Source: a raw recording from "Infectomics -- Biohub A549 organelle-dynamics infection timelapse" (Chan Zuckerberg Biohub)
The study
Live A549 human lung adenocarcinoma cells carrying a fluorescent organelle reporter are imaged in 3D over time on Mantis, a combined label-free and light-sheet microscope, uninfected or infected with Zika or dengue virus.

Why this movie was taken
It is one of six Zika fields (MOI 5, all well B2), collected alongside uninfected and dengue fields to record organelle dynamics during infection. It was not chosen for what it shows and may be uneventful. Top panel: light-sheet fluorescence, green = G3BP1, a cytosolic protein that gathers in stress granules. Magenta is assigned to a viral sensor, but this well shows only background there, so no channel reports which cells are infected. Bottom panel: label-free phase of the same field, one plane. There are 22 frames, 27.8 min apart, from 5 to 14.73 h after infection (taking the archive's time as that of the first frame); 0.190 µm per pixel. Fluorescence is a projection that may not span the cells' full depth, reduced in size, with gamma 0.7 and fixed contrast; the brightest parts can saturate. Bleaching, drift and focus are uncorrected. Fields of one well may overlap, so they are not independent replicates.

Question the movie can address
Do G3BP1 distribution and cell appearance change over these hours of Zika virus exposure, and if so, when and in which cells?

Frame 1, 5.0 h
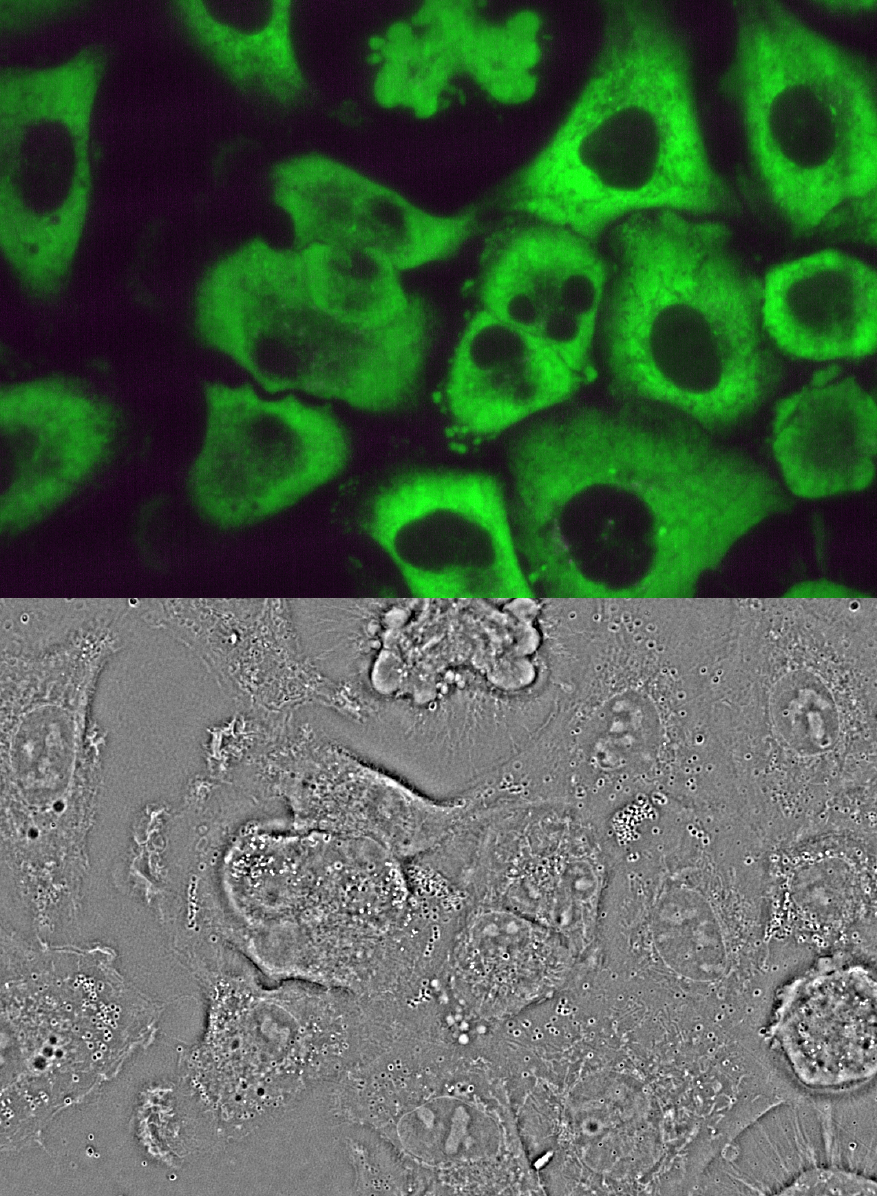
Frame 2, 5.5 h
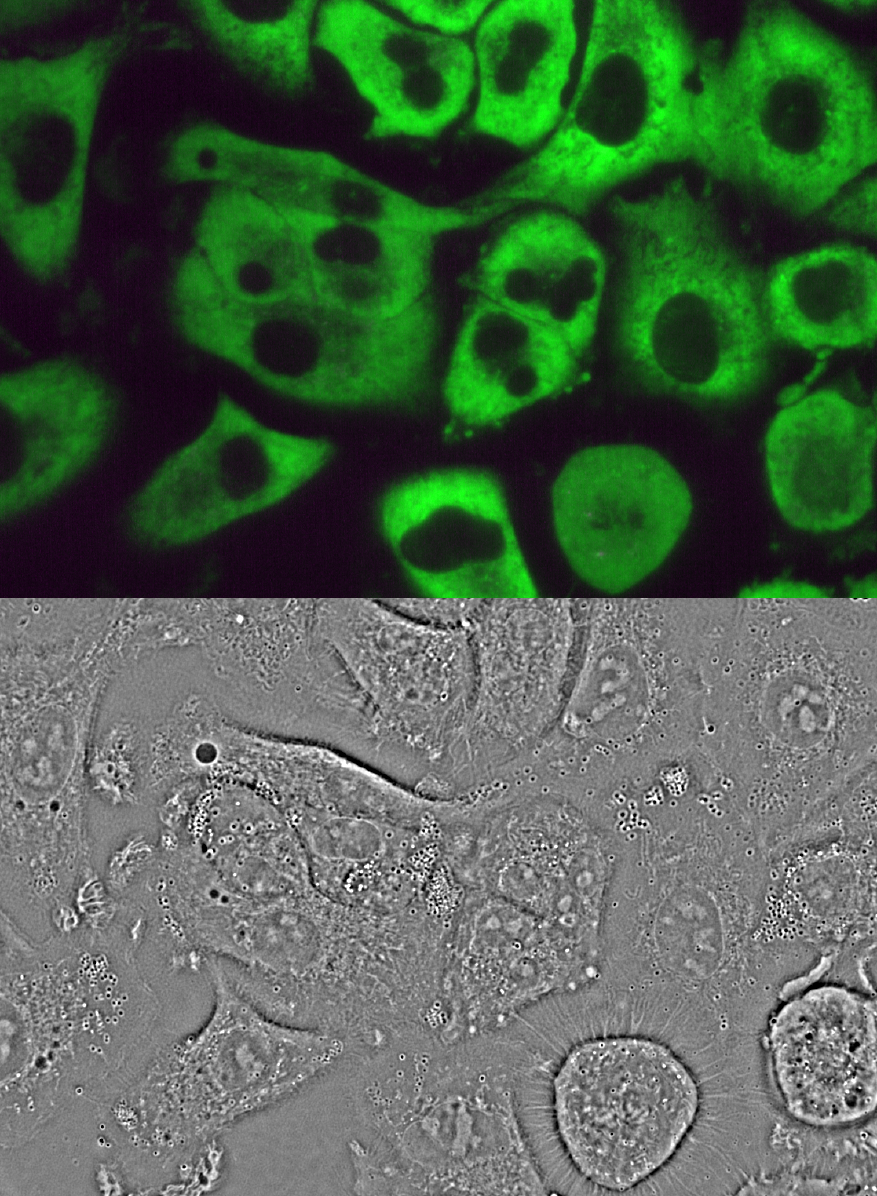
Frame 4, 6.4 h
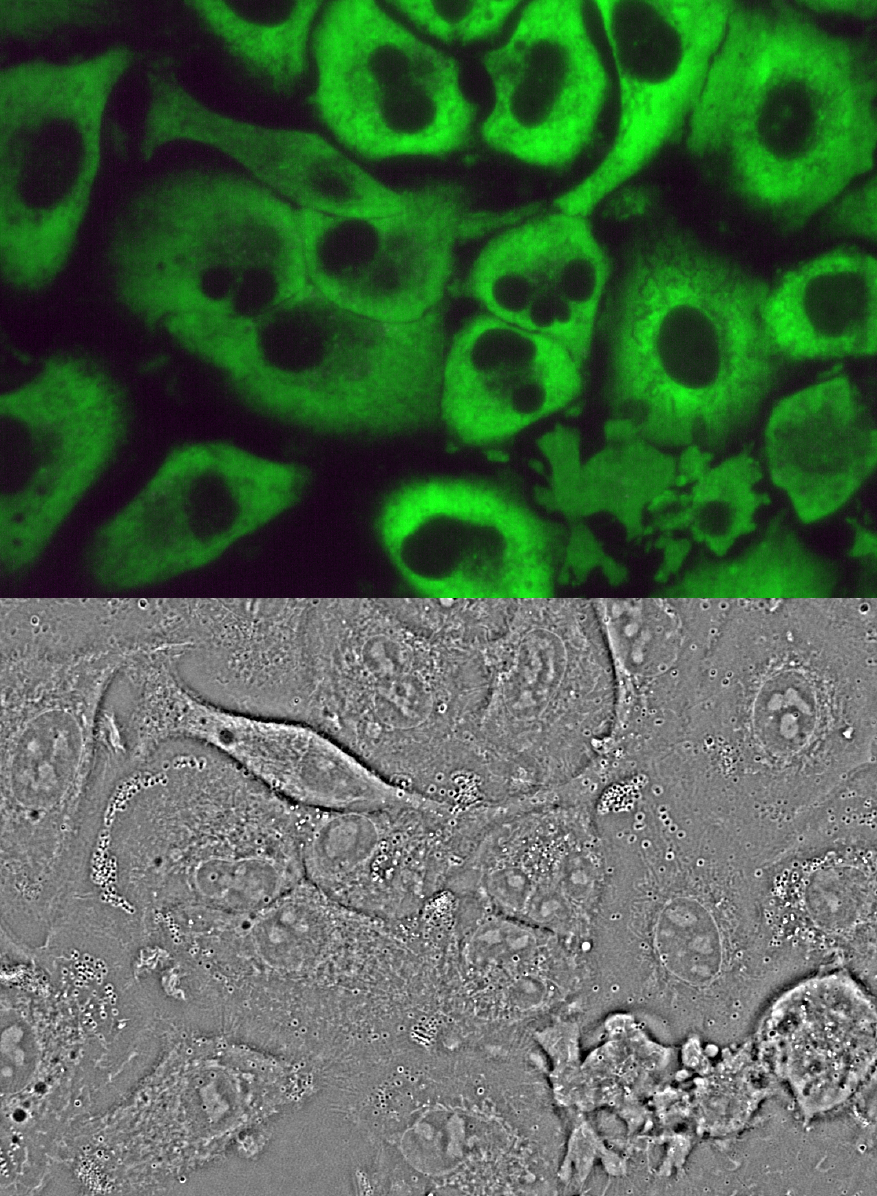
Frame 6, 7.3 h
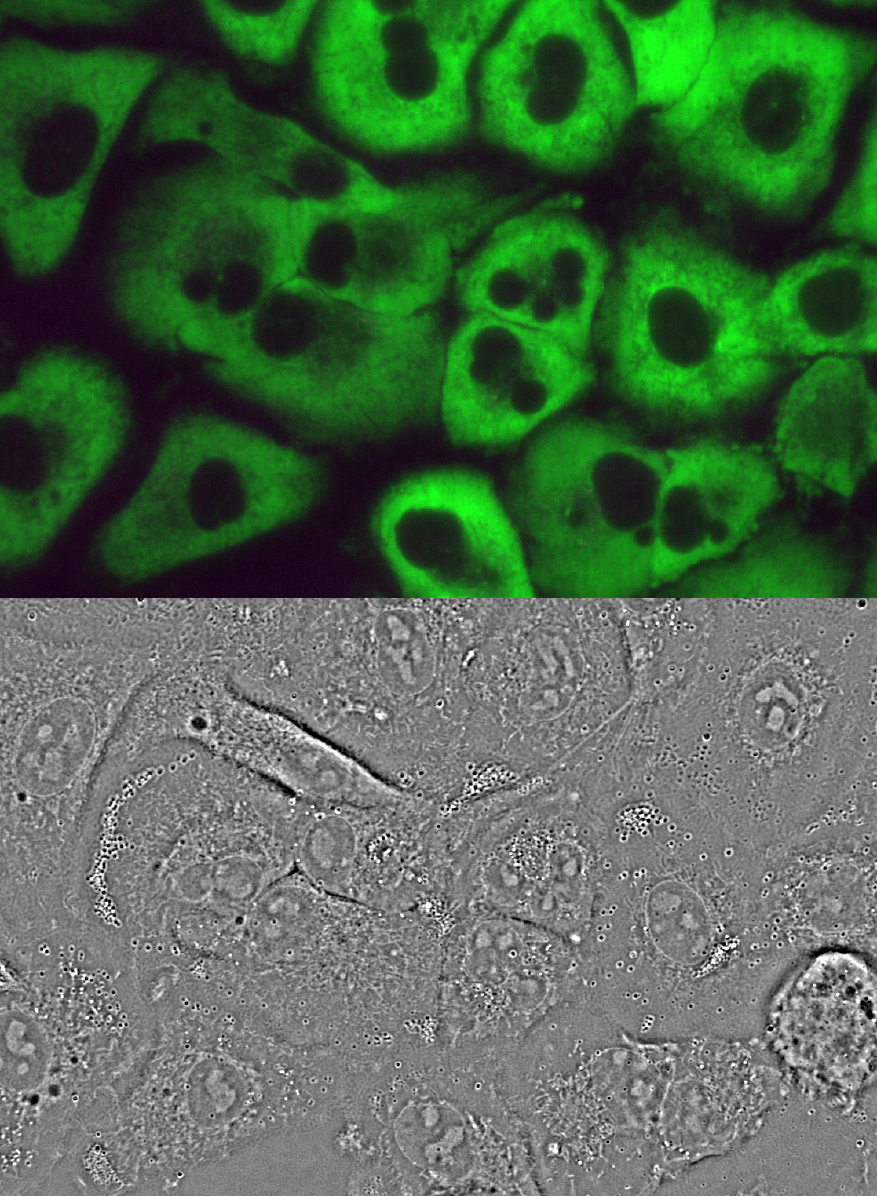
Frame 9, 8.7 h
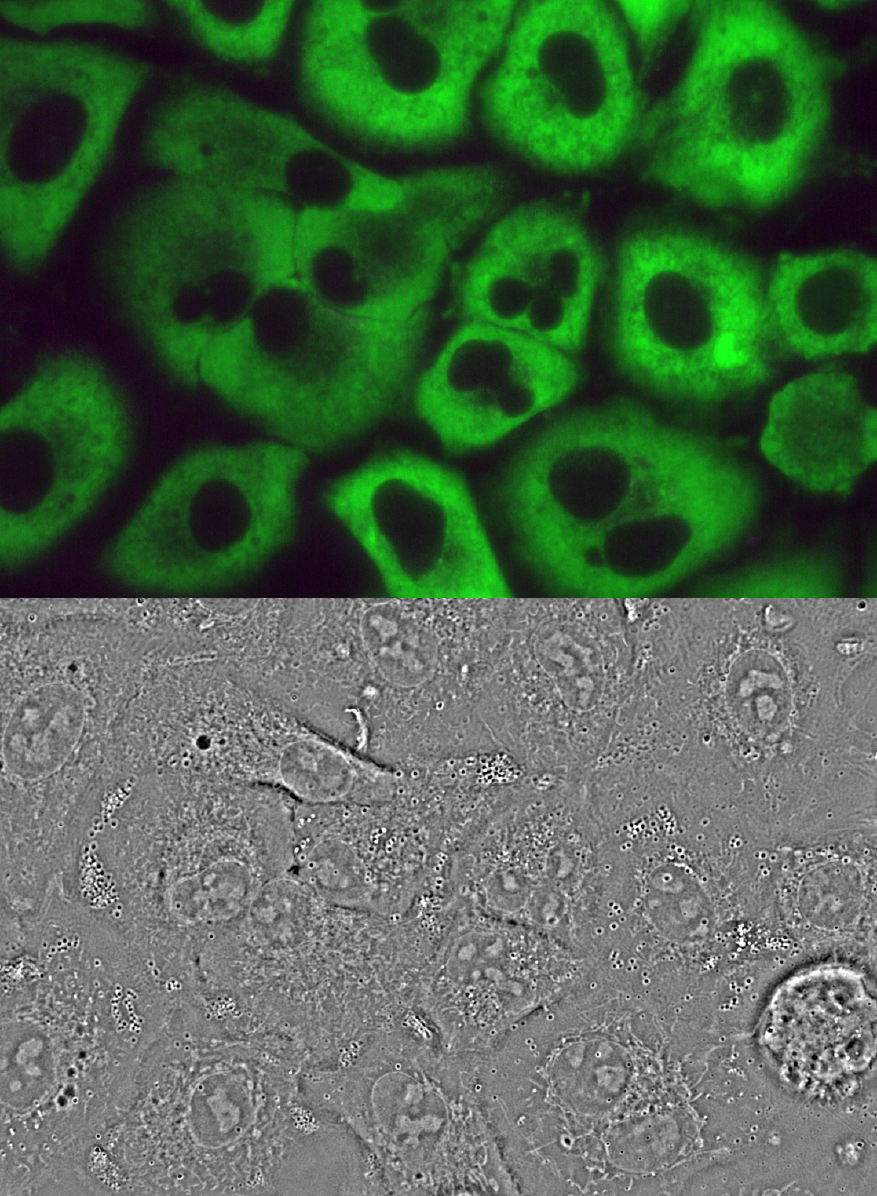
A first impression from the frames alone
Completed-looking division reverses into one binucleate cell, with the daughters' unequal G3BP1 levelling. Frames: the cell rounds (5.5-5.9 h), exits as ragged blebbing bodies (6.4 h), then shows two flat cells with separate nuclei and a border (6.9-7.8 h). The right daughter is the brighter. By 8.2 h the border is gone and by 8.7 h G3BP1 is nearly even around both nuclei. Knowledge: furrow regression makes a tetraploid binucleate cell, and an open cytoplasm lets soluble protein mix. Inference: the fusion is real and not an overlap, because border loss and levelling go together. The brightness difference before fusion could be unequal thickness or partial isolation by a narrow bridge. G3BP1 levelling could serve as an incidental readout of abscission failure.

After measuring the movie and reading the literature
A dividing cell's two daughters merge again
One cell divided into two flattened daughters that, about an hour and a half later, lost the border between them and became a single cell with two nuclei; the brightness difference between the two sides also faded, but whether their contents truly mixed was not tested.

What cannot be tested comes first. There is no membrane, midbody or DNA marker, and no measure of thickness, so neither the cause of this event nor true mixing of the two cytoplasms is shown.

The merger itself is real, in 1 of 3 divisions followed in this movie and 1 of about 8 over all movies opened. A spread cell with one nucleus at 5.0 h rounds up and by 6.4 h is two unequal blebbing bodies. From 6.9 to 7.8 h it is two flat daughters, each with a nucleus and organelle-rich zone, separated by a border in both channels. By 8.2 h the border is gone. The nuclei rearrange in one outline, the organelle zones join, and the cell stays binucleate to 14.7 h. Projection could hide a border in fluorescence, but the single-plane phase image agrees.

The brightness difference fades, less cleanly than first claimed. Mean right/left ratio was 1.36-1.23 before border loss, 1.06-1.12 in the next three frames and 0.94-0.98 after; cytoplasmic spread also fell. But the largest drop in medians (1.31 to 1.15) comes before border loss, and small boxes still read 1.22-1.44 on some later frames. Projected light depends on height, and the smaller right daughter probably flattened. A separate sister pair also lost contrast late without merging. Mixing and thickness are about equally likely, so the first reader's proof by coincidence fails; structure, not brightness, establishes the merger.

Furrow regression of an unfinished division is the best explanation, with fusion after full separation not excluded. The mother's nucleus was twice as large as the biggest of five others in its frame (7083 against 3559 pixels), though nuclei to 5320 pixels occur in an uninfected movie. A small micronucleus-like body lies beside the border and again beside a nucleus at the end. Both fit faulty chromosome segregation, but no bridge is seen and ploidy is unmeasured.

Nothing ties this to Zika: one event, no infection marker, and binucleate cells in an uninfected movie, one of which divides. No merger was seen in five other movies, but about five divisions give no rate.

The record mentions none of this. The nearest paper opened, PMC4891019, shows apparent division then daughter fusion after 3-7 h; PMC11090133 shows regression after midbody formation; PMC12217976 links it to unresolved DNA bridges; PMC8843819 already uses soluble GFP to time cytokinesis. What remains is one clear example in another cell line. Marker imaging and raw stacks with thickness correction would be needed to go further.

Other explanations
1) Overlapping cells, never merged (about 2%): against, border lost in single-plane phase as well as projected fluorescence, and one shared organelle zone to the end. 2) Fusion after completed abscission (about 12%): not excluded without a midbody marker; merging soon after division favours regression. 3) Levelling mainly by equalised thickness (about 50%): projected light depends on height, the cells flattened, and the fall starts before border loss. Of two separate sister pairs, one kept a ratio of 1.14-1.66 (75th percentile 1.33-1.66) from frames 13-20 and then fell to 1.08-1.24 at 22 without merging; the other went from 1.11 to 0.95 (crude discs including some nucleus). So contrast can also fall without merger. 4) Zika as cause (about 5%): 1 event, infection unreported, binucleate cells in an uninfected movie. The large nucleus was already there at the first frame, which is itself 5 h after exposure. 5) Light damage: cannot be tested; no unilluminated control.

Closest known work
PMC4891019 (opened, excerpts): nearest; chrysotile-treated RPE-1 and LC-HK2 cells divide, then daughters fuse after 3-7 h. Same: two cells, then one multinucleate cell. Differs: fibre trigger, other lines, no soluble-protein levelling in the passages read.
PMC11090133 (opened, excerpts): hepatocyte organoids furrow, form midbodies, then regress; 5-8% of M phases. Same sequence, other cell type.
PMC12217976 (opened, excerpts): unresolved DNA bridges can end in furrow regression with binucleate progeny; bridge rupture can generate micronuclei. Candidate mechanism, untested here.
PMC8843819 (opened, excerpts): soluble GFP passing between mouse blastomeres times the end of cytokinesis; the readout principle is therefore known.
PMC5303270 (opened by word search, no match): by abstract, Zika alters centriolar foci and spindle position.
PMC4910772 (opened, only Methods returned): by title and abstract, nanotube-induced binucleation.
PMC5355243 and PMC5180086 (not opened): asbestos binucleation; Zika mitotic abnormalities in neural progenitors.
Left as new: only an example in G3BP1-labelled A549 cells.

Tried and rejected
Small hand-placed boxes gave erratic ratios, some contradicting levelling (reported above); whole-cytoplasm masks were preferred, but their line is hand-placed and the right mask is small at frames 5-7 (2260-3023 px). First nucleus segmentation merged nuclei; a lower threshold still merges touching ones at frames 8, 16-18 and 21. First boxes on the 10.6 h sisters failed as cells moved; discs remain crude. Total-G3BP1 conservation was not tested: the cell touches neighbours and the lower edge. Divisions in other movies were followed by eye.

